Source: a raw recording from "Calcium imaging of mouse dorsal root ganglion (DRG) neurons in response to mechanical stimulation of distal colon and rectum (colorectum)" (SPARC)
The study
Mouse colorectum, spinal nerves and attached T12 to S1 DRGs are kept alive ex vivo in warm Krebs solution. The colorectum is distended, sheared by fluid flow, then perfused with chemicals (acidic hypertonic solution, inflammatory soup), to characterise colorectal afferents and map where they lie in the ganglia.

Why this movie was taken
It is one of many recordings collected across ganglia, mice and stimuli. It shows the S1 DRG of a 20-week male, zymosan group. The file name indicates mucosal shear (20-30 ml/min in the record); onset and offset times are not recorded. VGLUT2 sensory neurons express GCaMP6f (brighter when calcium rises); only a small share of a ganglion's neurons serve the colon. Top: widefield fluorescence, reduced in size. Bottom: the same field, aligned, showing each spot's rise over baseline relative to its surroundings (black none, white 4%), lightly smoothed. It hides field-wide changes and can light up with focus shifts, movement, debris or dust. The movie has 175 frames, one in 12 of 2100, over about 35 s (timed from this mouse's other recordings), so brief events can be missed. Scale unknown.

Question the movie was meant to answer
Do any neurons in this ganglion change their calcium signal during the mucosal shear recording, and if so which, where and when?

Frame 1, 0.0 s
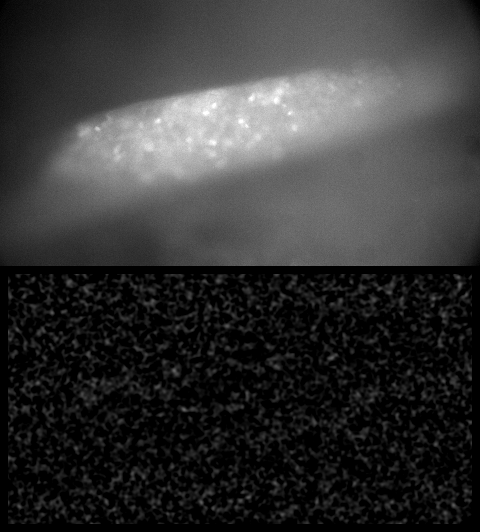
The S1 ganglion holds the cell bodies of sensory neurons whose peripheral axons run out to the pelvic organs and other sacral targets, and whose central axons enter the spinal cord. Colorectal afferents are a small minority among them. Flow along the mucosa should deform their endings in the colon wall, open mechanically gated channels and trigger spikes. When those spikes reach the soma, voltage-gated calcium channels open and GCaMP6f brightens, typically rising quickly and decaying over a second or so in other sensory neurons. The soma therefore reports what its distant ending felt. Zymosan is commonly used to sensitise colonic afferents, so responses here could be exaggerated, though one animal cannot show that.

At this moment the ganglion appears quiet. Its packed VGLUT2 neurons glow dimly, with a scatter of brighter round somata through the body of the ganglion, fading toward the nerve or root at each end. Those bright cells need not be firing: they may express more indicator, hold higher resting calcium, lie closer to focus, or be unhealthy. The rise-over-baseline view supports rest, since it shows only fine grain, as strong outside the ganglion as within it, and no soma-shaped rise. Whether shear has begun is unknown.

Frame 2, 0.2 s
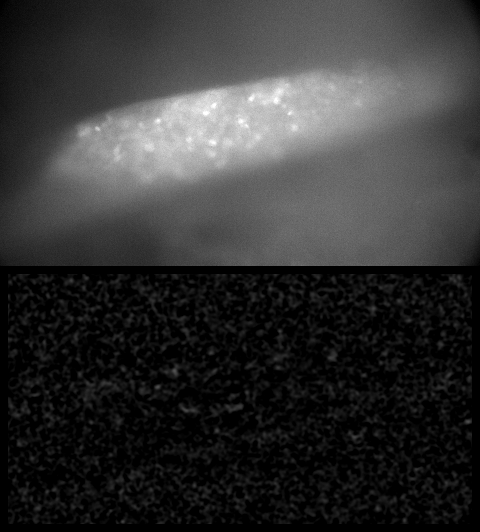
The ganglion's neurons stay at rest over this fifth of a second, with no soma showing a convincing calcium rise. The same somata stand out as before, equally sharp. The rise-over-baseline view stays near its noise floor, apart from a few very faint streaks and patches within the ganglion, some already hinted at in the previous frame.

Those marks are thin or irregular rather than filled and soma-shaped. The two clearest are curved edges, as dust on the optics would give when the tissue sits slightly off its average position, so they need not be cells at all. An afferent firing a burst would be expected to fill its whole cell body with signal, and GCaMP6f would hold that signal for several of these frames. In this type of preparation even a single spike usually raises somatic GCaMP6f by more than 3% [PMC6513768], so a spike in a well-focused neuron should show, though one in a deep or dim neuron could be lost in the grain. The silence cannot be read as insensitivity to shear, because flow may not have started and colorectal afferents are few here.

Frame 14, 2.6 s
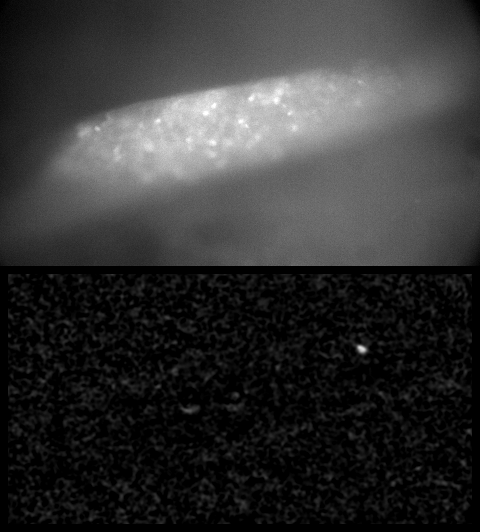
One neuron near the end of the ganglion, where the cell bodies thin out into the nerve or root, now appears to be taking up calcium, the first convincing candidate for activity. Its signal is compact and filled, at the site of a small bright spot in the raw view. A brief rise of about 2% at 0.8 to 1.2 s was gone by 1.4 s; the signal then returned from 1.6 s, wavered between about 1.5 and 3%, and by 2.6 s had reached nearly 6% above its surroundings.

This uneven climb would fit spikes arriving faster than the soma clears calcium, so that GCaMP6f signals add up. In this type of preparation single spikes usually give rises above 3% and begin to sum above about 0.5 Hz, yet stay distinguishable up to about 4 Hz [PMC6513768]. The first brief rise stands several times above the noise, so it may have been a spike or two. The neighbours stay dark, and the tissue and its sharpness are steady, so a focus shift or movement is unlikely. The thin crescents mid-ganglion persist unchanged; similar arcs lie over empty bath, so they are probably dust on the optics.

Shear could be driving this neuron, but spontaneous firing or input from a non-colonic target would look the same.

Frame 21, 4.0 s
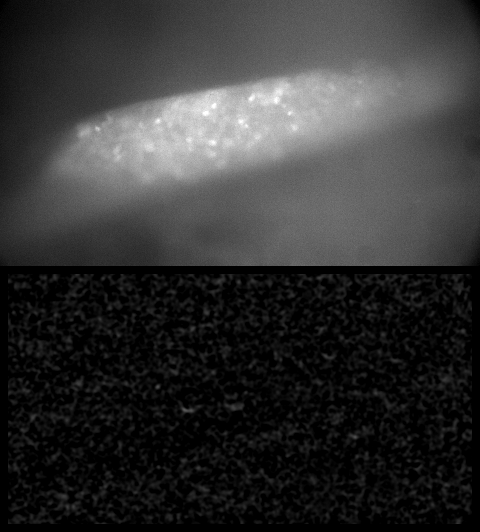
The candidate neuron at the tapering end of the ganglion has lost its calcium signal. It stayed between about 5 and 7% above its surroundings from 2.6 to 3.2 s, had halved by 3.4 s, fell to under 2% at 3.6 and 3.8 s, and was at the noise floor by 4.0 s. If this was firing, the spikes probably stopped around 3.2 s, and pumps and exchangers then cleared the soma's calcium until GCaMP6f dimmed.

The time course suits a neuron. The signal falls steeply, then trails off, reaching baseline about 0.8 s after its peak. In this type of preparation somatic GCaMP6f usually returns to baseline within 1 to 2 s [PMC6513768], so this decay is at the quick end rather than out of range. The site does not move while it dims, a faint spot remains there in the raw view, and the somata keep their sharpness, all of which argue against passing debris or defocus.

No other soma joined in, and the mid-ganglion crescents persist through the whole rise and fall without following it. A brief, solitary event says little about shear without a known flow onset; a repeat at this site would strengthen the case for a neuron.

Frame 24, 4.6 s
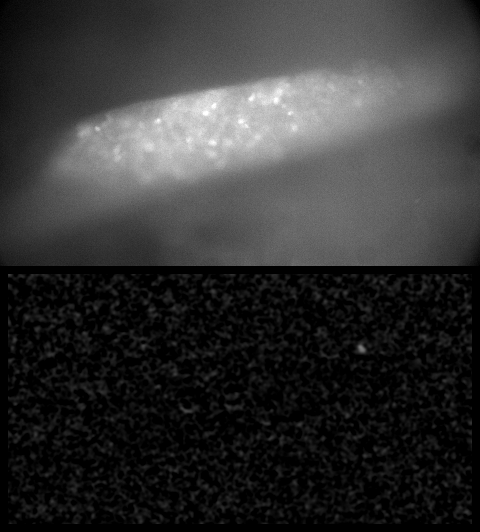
The candidate neuron at the tapering end of the ganglion may be firing again. A compact, filled signal appears at the same site, over a small spot in the raw view, about half a second after the earlier event reached the noise floor. It is absent at 4.4 s and about 4% above its surroundings at 4.6 s. GCaMP6f can rise this fast when a spike or short burst opens the soma's calcium channels; single spikes usually exceed 3% in this type of preparation [PMC6513768], so even one or two spikes could suffice. A return to one place favours a real cell over passing debris.

So far the rise rests on one frame, so its decay will be the test: a steep fall with a short tail would fit calcium clearance.

No other soma joins in, and the mid-ganglion crescents persist with only slight changes, as dust on the optics would. Intermittent firing by one neuron could be ongoing activity or a response to shear; without a known flow onset, these cannot be separated.

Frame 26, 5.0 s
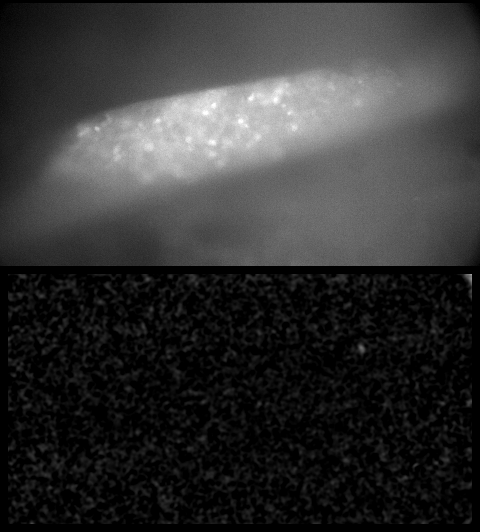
The candidate neuron at the tapering end of the ganglion probably still holds raised calcium, so its second rise is no longer a one-frame event. It remains near 4% above its surroundings at 4.8 s and has fallen to about 1.5%, still above the noise, at 5.0 s. A rise of this length fits a spike or a few, followed by calcium clearance that is steep at first and slower afterwards.

The field steps sideways and upward slightly at 4.8 to 5.0 s, and as it does the mid-ganglion crescents vanish. Marks that depend on where the tissue lies are what dust fixed on the optics would give, so they probably say nothing about cells. The candidate keeps its place on the tissue through the step, which makes it harder to dismiss as the same effect. The somata stay as sharp as before, so the dimming at 5.0 s is not defocus. The new glow at the field corner lies outside the ganglion and fits the shift.

No other soma rises. The small shift might come from the flow or a colon contraction tugging on the nerve, but nothing here shows which.

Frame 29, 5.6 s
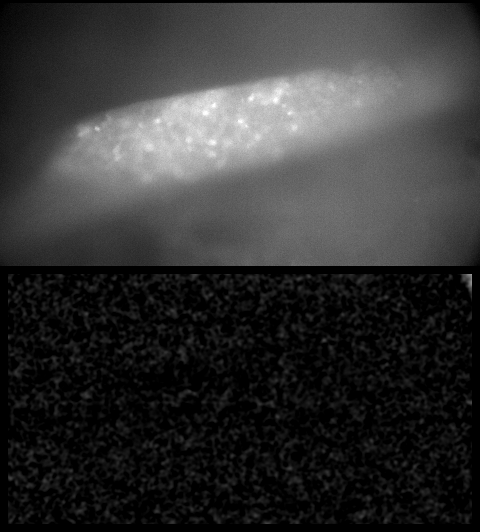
The candidate neuron at the tapering end of the ganglion has probably stopped firing and cleared its calcium, ending its second event. Its signal stays near 1% above its surroundings at 5.2 and 5.4 s and is lost in the noise by 5.6 s. The steep fall at 5.0 s with a short tail is what is expected when pumps and exchangers remove calcium from the soma. Baseline returns about 1 s after the peak, within the 1 to 2 s usual in this type of preparation [PMC6513768], and the somata stay sharp, so defocus did not hasten it.

A broad dark patch crosses the middle of the ganglion at 5.4 and 5.6 s, moving along it between the two frames. It is probably the shadow of something drifting above the tissue, because a soma gaining or losing calcium would stay in place. The thin streaks near it from 5.2 s are arcs like the earlier crescents but on the opposite side, as dust on the optics would give once the tissue has shifted the other way.

No other neuron rises. Two events at one site suggest intermittent firing, but their link to shear remains unknown.

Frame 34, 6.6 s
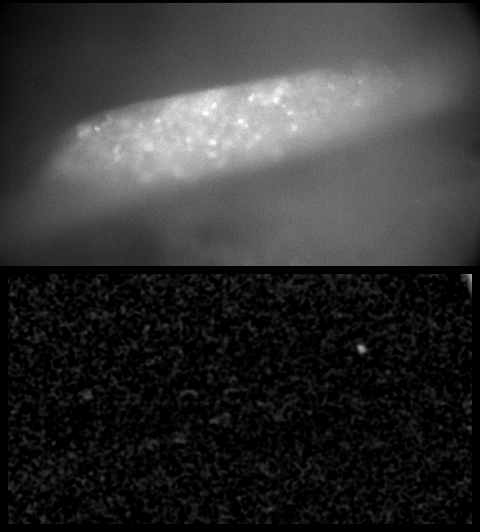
The candidate neuron at the tapering end of the ganglion begins a third probable calcium event. Its compact, filled signal is barely above the grain at 6.2 s, reaches nearly 4% above its surroundings by 6.4 s and holds there at 6.6 s, over a small spot in the raw view. This abrupt rise, then a held level, fits a few spikes, or a short train, bringing calcium in about as fast as the soma clears it. The onsets, near 0.8, 1.6, 4.6 and 6.3 s counting the first small rise, are unevenly spaced, as irregular firing could produce.

The mid-ganglion arcs are clearer at 6.4 s, but they now trace the upper edges of the same rings whose lower edges showed before the field stepped near 5 s. Dust on the optics would do this, and the tissue does not step again as the candidate rises, so movement is an unlikely cause.

A faint patch over a bright cluster at the opposite end, present since about 5.2 s, strengthens slightly. It also followed the field step and sits on high-contrast cells, so it is too weak and too easily explained to call a second active neuron. Repetition supports a real cell but does not tie it to shear.

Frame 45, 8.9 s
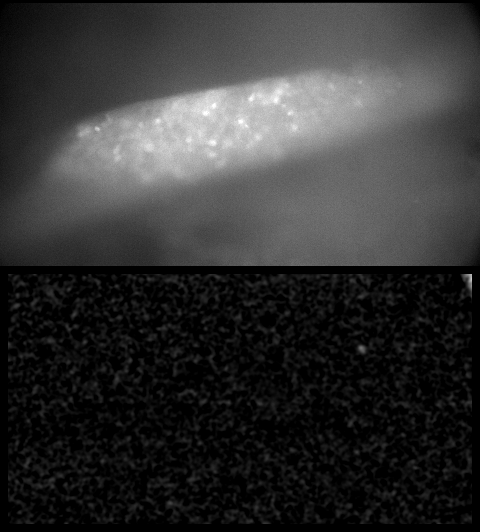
The candidate neuron at the tapering end of the ganglion sustains its third calcium event for over two seconds, the longest so far, then loses most of it. Its signal runs between about 3.5 and 5% above its surroundings from 6.8 to 7.4 s, dips to about 2.5% at 7.6 s, climbs to about 6% from 8.0 to 8.4 s, and has fallen back to about 2.5% by 8.9 s. A held level, a brief lapse and a second climb would fit spiking that nearly balanced calcium clearance, paused, then resumed as a faster burst.

The signal halves within about 0.4 s of its plateau, as it did after the first event. The other somata stay equally crisp and this spot keeps its place, so neither defocus nor local movement readily explains the fall; calcium clearance does.

The faint patch at the opposite end weakens at 7.0 s, lingers near the grain until about 8.4 s and then fades, never becoming a filled soma, so it was probably not a second active neuron. Faint arcs persist mid-ganglion without following the candidate's rise and fall. The neuron still acts alone, and its link to shear remains unknown.

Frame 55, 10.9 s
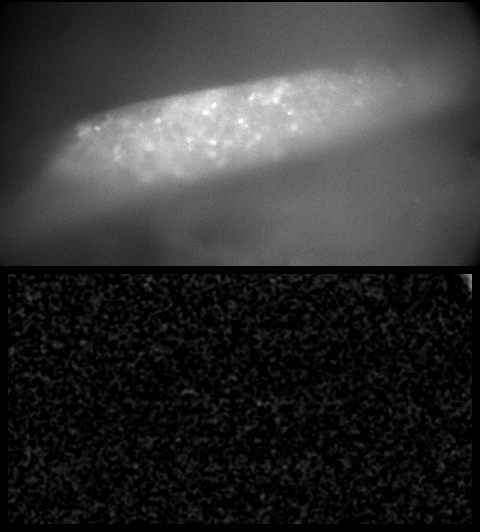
The candidate neuron at the tapering end of the ganglion has returned to its resting calcium level and stays there, so its third event is over. The faint signal left at 8.9 s is lost in the grain by 9.3 s and does not reappear through 10.9 s, while the raw spot at that site is only faint. With few or no spikes arriving, pumps and exchangers would hold the soma's calcium low. This pause of at least 1.6 s is about twice as long as the silences between its earlier events. It could reflect a weakening drive at the ending, reduced excitability after the longer train, or simply irregular firing.

The weak arcs and streaks mid-ganglion, present since the field stepped near 5 s, continue at about the same strength while the candidate is silent, further evidence that the two have separate causes. No other soma shows a filled rise. The pause cannot be read as adaptation to shear or as the flow ending, since neither flow time is known.

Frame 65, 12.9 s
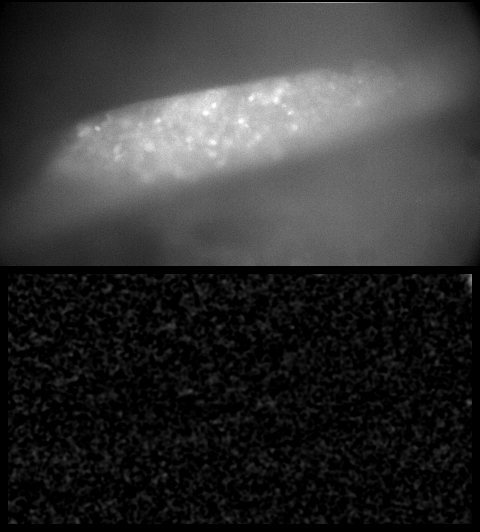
The ganglion's neurons stay at rest through this interval, and the candidate neuron at the tapering end remains silent. No compact signal reappears at its site between 10.9 and 12.9 s, so its pause now lasts at least 3.6 s, the longest of the recording so far. A soma receiving few or no spikes would keep calcium at this low level. The somata stay as sharp as during its events, so a repeat of the same size would have been seen, although a much weaker rise could still pass unnoticed.

The mid-ganglion arcs and streaks flicker near the noise level. They stay in the same places and never fill a soma, as dust on the optics would, so they do not report calcium entry.

The three events therefore form a cluster that ended by about 9 s. That could be a temporary drive at the ending that has since ended or adapted, or a spontaneous burst; without flow times, the pause does not favour either.

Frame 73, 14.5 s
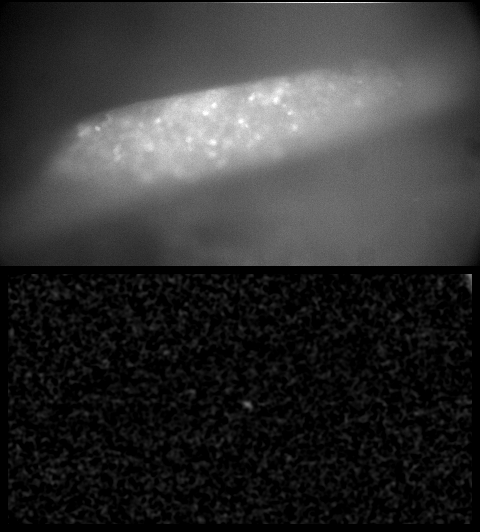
A second neuron, in the middle of the ganglion toward its lower margin, may now be taking up calcium. Its compact signal is barely above the grain at 13.5 s, steadier by 13.7 and 13.9 s, and clearest at 14.3 and 14.5 s, when it stands about 2% above its surroundings. It lies among dim somata rather than on one of the brightest cells. A climb over about a second is slow for one spike, but would fit repeated spikes whose calcium entry outpaces clearance.

The somata keep the same sharpness and the field makes no step over this interval, so refocusing or movement does not readily explain the rise. The much brighter somata nearby show no comparable signal, and the fixed streak just beside the site does not rise with it. The patch is small and weaker than the events at the tapering end, so it still needs its decay to decide.

The candidate at the tapering end stays silent, so the two sites are not driven together. Different endings or thresholds could explain that, as could independent spontaneous firing.

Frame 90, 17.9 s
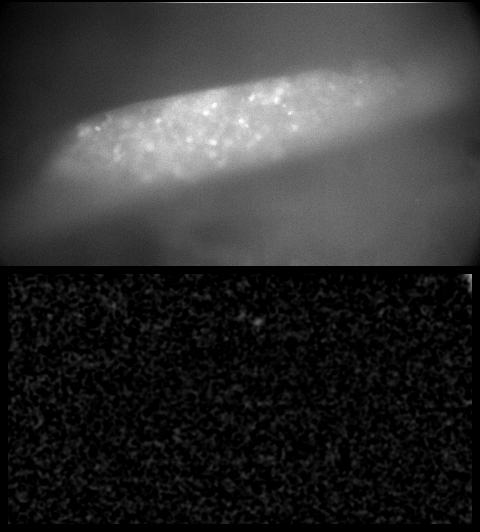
The possible second neuron, toward the ganglion's lower margin, probably held raised calcium until about 17.5 s, then lost its signal by 17.9 s. Its compact signal stays in place, mostly 2 to 3% above its surroundings, apart from a brief sag to about half near 16.2 s. A plateau of about three seconds would fit repeated spikes whose calcium entry matched clearance, with a short lapse. The loss within about 0.4 s is quick, although so weak a signal needs little decay to reach the noise floor. The somata stay about as crisp and the field does not step, so neither defocus nor tissue movement explains the loss.

Two or three small spots appear beyond the ganglion's upper edge by 16.1 s and travel along it together, so they are drifting particles, not neurons. Neither candidate site moved like this, which argues against free debris, though a particle that lodged and then broke loose could mimic either. The drift shows that the bath is moving, not that mucosal shear is on. The tapering-end candidate remains silent.

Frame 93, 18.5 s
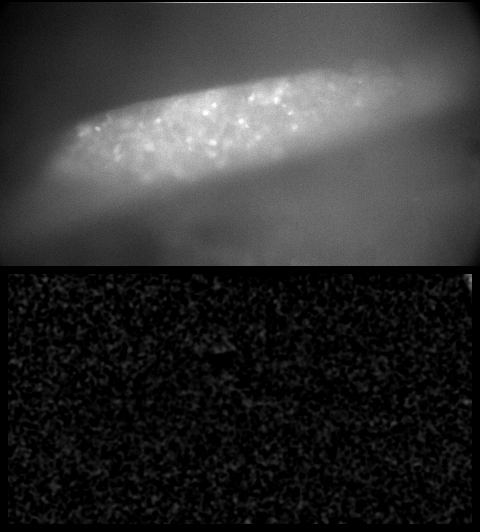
Both candidate neurons stay near resting calcium over this interval, and no other soma shows a filled rise. The second candidate, toward the lower margin, does not recover after its signal was lost by 17.9 s, which fits an end to firing followed by calcium clearance. The somata keep their sharpness, so a return to its earlier level would have been seen. The candidate at the tapering end has now been silent for about nine seconds, far longer than the gaps between its three events.

The one new change is a broad, faint patch along the ganglion's upper edge at 18.3 s, sharpening by 18.5 s over a dark band just inside the tissue. Calcium entering a neuron would stay within one soma and would not darken the tissue beside it. The patch also moves between the two frames, from the bath onto the ganglion, so it is probably a blurred particle drifting over the edge, showing bright against the bath and dark against the tissue. The drifting spot seen outside that edge at 17.9 s reaches the edge at 18.1 s and blurs out, as free debris leaving focus would.

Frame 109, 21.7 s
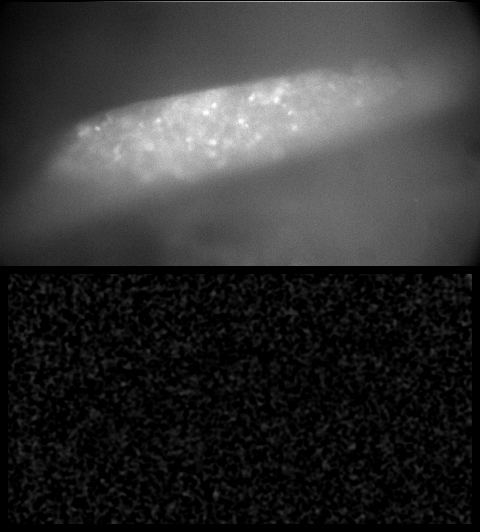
The ganglion's neurons stay at rest for these three seconds, with no soma showing a filled calcium rise. The rise-over-baseline view is mostly fine grain, little stronger over the ganglion than outside it. A slight thickening of that grain toward the tapering end at 19.5 s is gone by 20.1 s and is too weak to count as a fourth event. The somata look as crisp as at 18.5 s, so defocus is unlikely to be hiding a sizeable transient, though spikes in deep or dim neurons could still be missed.

The tapering-end candidate has now been silent for over 12 s and the lower-margin one for nearly 4 s. Both probably receive few or no spikes, leaving calcium at its resting level. The dark patch from the upper edge slides further across the ganglion at 18.7 to 19.1 s and then fades from view, so it was a particle or its shadow passing over the tissue, not a neuron losing calcium. Without flow times, this quiet could mean no stimulus, adaptation, or neurons that do not serve the colon.

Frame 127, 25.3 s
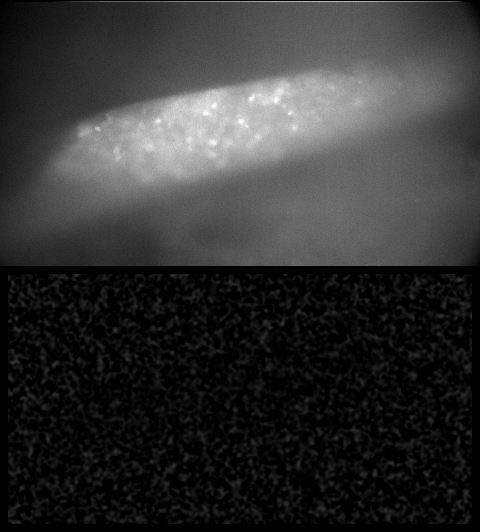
The ganglion's neurons remain at rest for another 3.6 s, and neither candidate fires detectably. No compact, filled signal appears at either site or over any other soma, and the bright somata keep their pattern and sharpness. The tapering-end candidate has now been silent for about 16 s and the lower-margin one for over 7 s, so both somata probably receive few or no spikes and hold calcium at its resting level. In this type of preparation a single spike usually exceeds 3% of baseline [PMC6513768], so in well-focused neurons this quiet probably means little or no firing; deep or dim neurons could still fire unseen.

The mid-ganglion arcs fade too. They come from dust on the optics and show only when the tissue lies away from its average position, so their absence says that it now lies near that position, not that anything in the cells has changed. The tapering-end events rose and fell while the tissue kept its place, apart from one small step near 5 s, so local movement is a poor explanation for them. One mechanical disturbance, such as a colon contraction or flow, might still have both caused that step and excited an ending, but this quiet cannot test that.

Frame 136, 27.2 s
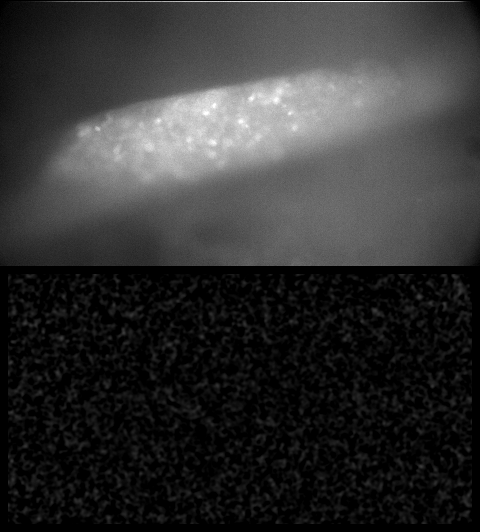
The ganglion's neurons stay at rest for another two seconds: neither candidate site nor any other soma shows a filled calcium rise above the grain. The tapering-end candidate has now been silent for about 18 s and the lower-margin one for over 9 s. Their somata probably receive few or no spikes, and calcium stays where pumps and exchangers set it.

The somata keep their pattern and sharpness, so a transient as strong as those at the tapering end should have been visible, though single spikes could still be missed. A very faint arc mid-ganglion at 27.2 s barely exceeds the grain and is not soma-shaped, so it does not count as activity.

The detectable events therefore remain confined to the first 18 s. A drive that ended or adapted would leave this pattern, but so would sporadic spontaneous firing or local movement that has since settled.

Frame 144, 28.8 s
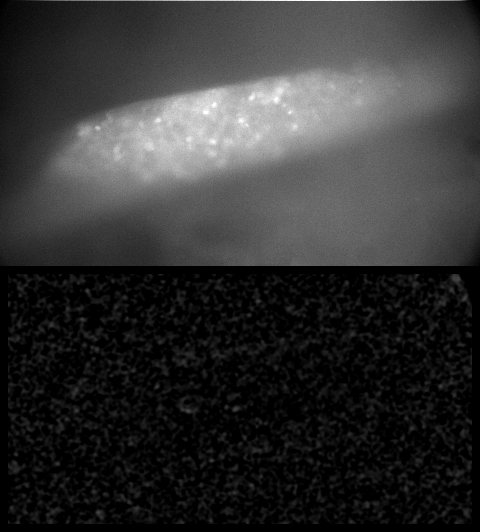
The ganglion's neurons stay at rest, and the one new mark is probably not a cell. Mid-ganglion, the arc that barely exceeded the grain at 27.2 s becomes a clearer crescent by 28.2 s and an incomplete ring around a darker centre by 28.8 s. GCaMP6f largely stays out of the nucleus in healthy neurons, so calcium entering the cytoplasm could in principle leave a ring. Here, though, the ring lies exactly where the crescents of the first five seconds lay, with a second, fainter arc beside it as before. The field steps slightly at 28.0 to 28.8 s and a glow at the field corner strengthens, as it did with the step near 5.0 s. Dust fixed on the optics shows one edge or the other as the tissue shifts beneath it, so these rings probably report position rather than calcium.

The tapering-end candidate has been silent for over 19 s and the lower-margin one for about 11 s, so neither shows a renewed drive.

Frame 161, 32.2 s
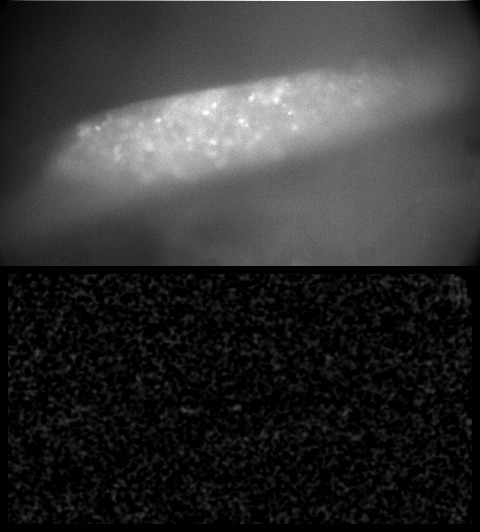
The ganglion's neurons stay at rest through this interval, with no filled calcium rise over any soma. The mid-ganglion ring is gone by 29.4 s without ever filling in, and a thin crescent then returns along its lower side, faint at 30.0 s and still present at 32.2 s, barely above the grain. Calcium spreading through a soma's cytoplasm should raise the whole cell body and then fade, not leave one edge flickering for seconds. The small mark beside it, visible at 28.8, 30.0 and 32.2 s, is the lower edge of the second ring. Both sit where they did in the first five seconds, so they are probably dust on the optics, showing again because the tissue has shifted back toward its early position.

The tapering-end candidate has been silent for about 23 s and the lower-margin one for about 14 s, while the bright somata keep their pattern and sharpness. Both neurons probably remain near resting calcium, with no detectable renewed drive, whether or not shear is still on.

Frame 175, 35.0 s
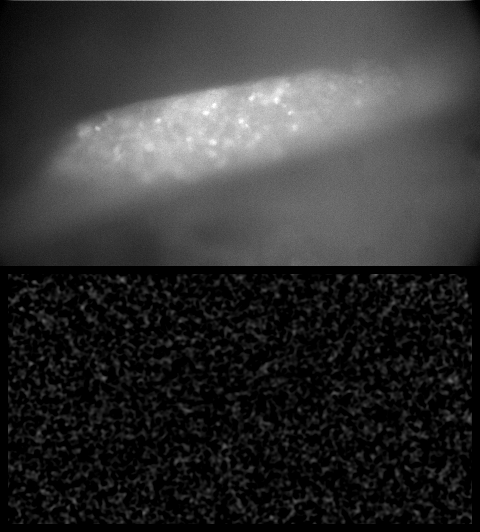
The ganglion's neurons end the recording at rest, with no soma showing a filled calcium rise. The mid-ganglion crescents, which are probably dust on the optics, flicker through 34.8 s and are barely traceable at 35.0 s. The stronger grain at 35.0 s covers the bath as well as the ganglion, so it is noise rather than a shared calcium rise, though it could hide a weak one.

The tapering-end candidate has been silent for about 26 s and the lower-margin one for about 17 s, so both somata probably receive few or no spikes. Overall, the movie supports two probable active neurons: one with three main events between about 1.6 and 9 s after a brief first rise, and a weaker one active from about 13.3 to 17.5 s. The weaker one gains support from another shear recording of this ganglion, in which a compact rise of about 5% appears at the same place in the tissue. Without flow times or proof that either serves the colon, neither can be called shear-responsive, and the other neurons' silence does not show insensitivity.

